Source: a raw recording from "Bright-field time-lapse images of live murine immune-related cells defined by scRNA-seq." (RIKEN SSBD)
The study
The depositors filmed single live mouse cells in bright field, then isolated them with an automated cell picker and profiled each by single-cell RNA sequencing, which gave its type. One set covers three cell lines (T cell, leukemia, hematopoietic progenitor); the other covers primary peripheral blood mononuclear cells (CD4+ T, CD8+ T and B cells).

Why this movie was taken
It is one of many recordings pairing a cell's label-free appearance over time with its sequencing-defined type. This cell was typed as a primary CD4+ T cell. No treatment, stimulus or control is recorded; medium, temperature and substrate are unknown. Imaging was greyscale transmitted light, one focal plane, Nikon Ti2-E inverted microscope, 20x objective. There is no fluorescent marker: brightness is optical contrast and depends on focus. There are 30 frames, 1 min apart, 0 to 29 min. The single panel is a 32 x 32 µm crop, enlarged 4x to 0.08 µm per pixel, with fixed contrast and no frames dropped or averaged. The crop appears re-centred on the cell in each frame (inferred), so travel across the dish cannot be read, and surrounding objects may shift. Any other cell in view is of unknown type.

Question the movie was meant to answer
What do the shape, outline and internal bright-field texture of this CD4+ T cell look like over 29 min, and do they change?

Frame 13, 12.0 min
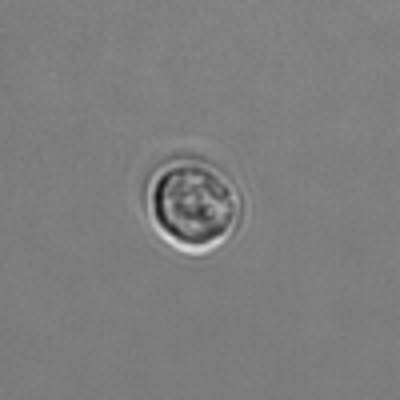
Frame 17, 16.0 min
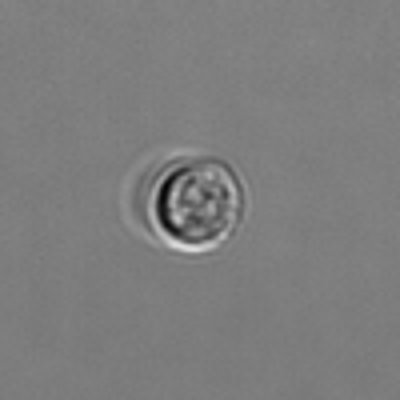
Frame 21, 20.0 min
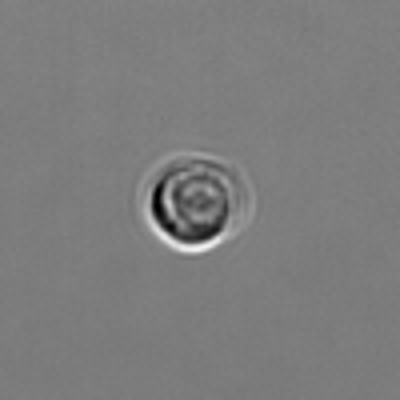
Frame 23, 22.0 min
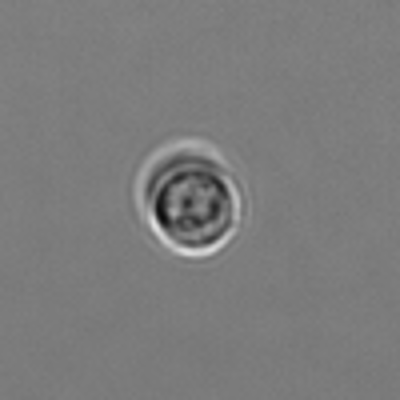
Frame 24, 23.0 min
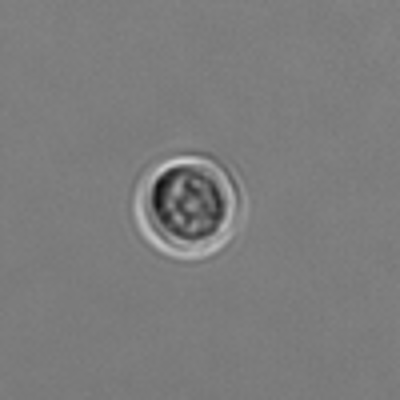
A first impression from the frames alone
The faint second outline seems to take over from the original one: a contrast hand-over, not a repeated protrusion. Seen: at 11–16 min the displaced outline is faint and diffuse beside a sharp, dark-edged body. By 22 min it is strong. At 25 min two discs of similar contrast are both visible through their overlap, the left with a broader rim and the right with a thinner one. At 29 min one broad-rimmed disc remains, resembling the later outline more than the original. The one-sided dark edge also fades to an even dark ring over the same period. Inference: two views of one cell at different focal depths, mixed with slowly changing weights, would explain the whole-cell curvature, the different rim sharpness, the transparency and the gradual exchange together. The earlier record that background grain weakens near 19–21 min and partly recovers fits, because mixing reduces noise most near equal weights. Two real lymphocytes at different heights, with focus drifting from one to the other, is the main biological alternative. It would matter because the cell in view at the end, and perhaps the one picked and sequenced, might not be the one first filmed. The lower bright rim already thickens on the sharp body from 10 min, so a pure cross-fade of two fixed views is too simple.

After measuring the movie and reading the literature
Ghost cell outline is probably an image-blending artefact
The second outline that seems to replace this T cell is best explained as two exposures of the same cell blended into one picture, probably where neighbouring camera tiles overlap, and not as a protrusion or a second cell; the same pattern appeared in 3 of the 6 movies examined.

A resting blood lymphocyte is nearly round, so a second curved outline beside it could be a lobe, a neighbour, or another image of the same cell. What cannot be tested comes first: no raw tiles, z-planes, acquisition settings or nuclear label are available, so the mechanism below is inferred.

The observation holds in this cell. A faint displaced rim appears at frame 12, strengthens, and at frame 26 two transparent discs overlap; by frame 30 one broad-rimmed disc remains. The late disc's fitted weight climbs from 0.09 to about 1, not strictly steadily, and frame 26 needs two discs 1.7 um apart (71% of variance against 11%). The fit does not show the early disc fading; its template fits poorly, so that half rests on the eye.

A biological cause struggles with the background. Grain in empty medium falls as the ghost grows, 1.54 to 0.98, then partly recovers to 1.18. Averaging independent exposures does this; another cell or a protrusion does not.

Whole-cell ghosts occur in 3 of 6 movies: this one, a CD8+ cell (plate1_92) and a B cell (plate1_17). Three CD4+ movies have no such ghost and flat grain. Fitted weights predict grain with r = 0.97, 0.82 and 0.66 in the three, the first on selected frames. In plate1_92 grain falls to 0.73 of its plateau; theory for two equal exposures is 0.71.

Grain is also graded across the field in 3 of 3 ghost movies, against 1 of 30 windows in the ghost-free ones. The gradient reverses as the minimum passes in 2 of 3. An artificial blend with a travelling ramp reproduces that reversal. This is expected if the re-centred crop carries the cell through a blended overlap of neighbouring tiles taken moments apart at different focus.

Some measurements do not fit a single seam. Grain here drops further than two exposures allow, and ends lower than it began. Slopes also occur without an obvious ghost early in this movie, in plate1_17 frames 7-18 and late in plate1_92. A tile corner or second seam could explain these, untested.

So averaging of raw exposures is not merely possible but the leading explanation (95%), and tile overlap its likeliest form (80%). Replacement by another cell is about 3%. The record mentions no tiling, and no paper was found. Blending of overlapping tiles is standard in the nearest paper opened, MIST, so no new biology remains. The use is quality control: in the 6 movies examined, 3 contain blended frames that should be masked before shape or texture is related to gene expression; the rest of the dataset was not counted.

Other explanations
Mixing with weights uniform over the field (time interpolation, z projection or averaging): explains ghosts and an overall grain drop; against it, 3 of 3 ghost movies have grain slopes and 2 of 3 reverse. About 7%.
Position-dependent mixing other than tiles (for example locally chosen focus fusion, or other depositor processing): not distinguished from tiles by these data. About 8%.
Two real lymphocytes at different heights: explains transparent discs and different rims; against it, a cell cannot lower grain in empty medium around it, and grain tracks the ghost in 3 of 3 ghost movies. No nuclear dye or raw image exists to exclude it directly. About 3%.
Lobe or bleb of one cell: explains a one-sided rim; against it, complete overlapping discs at frame 26 here and frames 15-19 of plate1_92. Under 1%. (Real shape changes do occur elsewhere, for example plate1_92 frames 7 and 23.)
Focus drift of one exposure: explains dark edge turning to bright rim and may contribute; cannot give two displaced outlines. Under 1% as sole cause.

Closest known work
PMC5504007 (MIST stitching tool; opened, matching passage read), nearest opened: states that linear or non-linear blending is applied to tiles in overlaps. Same: the operation inferred here. Differs: the search words 'ghost', 'moving cell' and 'migrat' returned no passage on ghosts of moving cells; different data. What is left as new: only that 3 of 6 movies of this dataset appear to carry the artefact.
PMC7406032 (EVOS tiled wells; opened, matching passages read): whole wells imaged as multiple overlapping fields. Same: tiled well imaging. Differs: no ghosts in the passages returned.
PMC4732040 (surveillance video stitching; not opened, abstract only): ghosting by moving foregrounds in stitched video. Same: suspected mechanism. Differs: not microscopy.
PMC8623113 (stitched panoramas; not opened, abstract only): lists ghosting as a stitching distortion. Same: artefact class. Differs: not cells.

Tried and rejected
Spatial blur as the cause of lower grain: the neighbour-difference ratio stays about 0.76-0.90 in all movies without following the grain. Single-disc fits: fail at frame 26 but do almost as well as two discs in near-concentric frames (f25, f28: 0.81-0.82 against 0.83-0.85), so those frames do not discriminate. Uniform z or time mixing: considered first, dropped after the grain maps. Two exposures of unequal grain: improves plate1_17 (r 0.66 to 0.94), barely helps here (0.82 to 0.84). The high grain at the start of plate1_17 (f1-5) comes from a neighbouring cell at the edge and is not used. In plate6_63, late slopes (p 0.008-0.03) coincide with the cell breaking up and objects entering. In plate1_92 the fit missed a ghost visible by eye at f13 and f15, and its R2 is low for the misshapen cell of f23 (0.38); those frames are not in the r = 0.97, which is therefore optimistic.

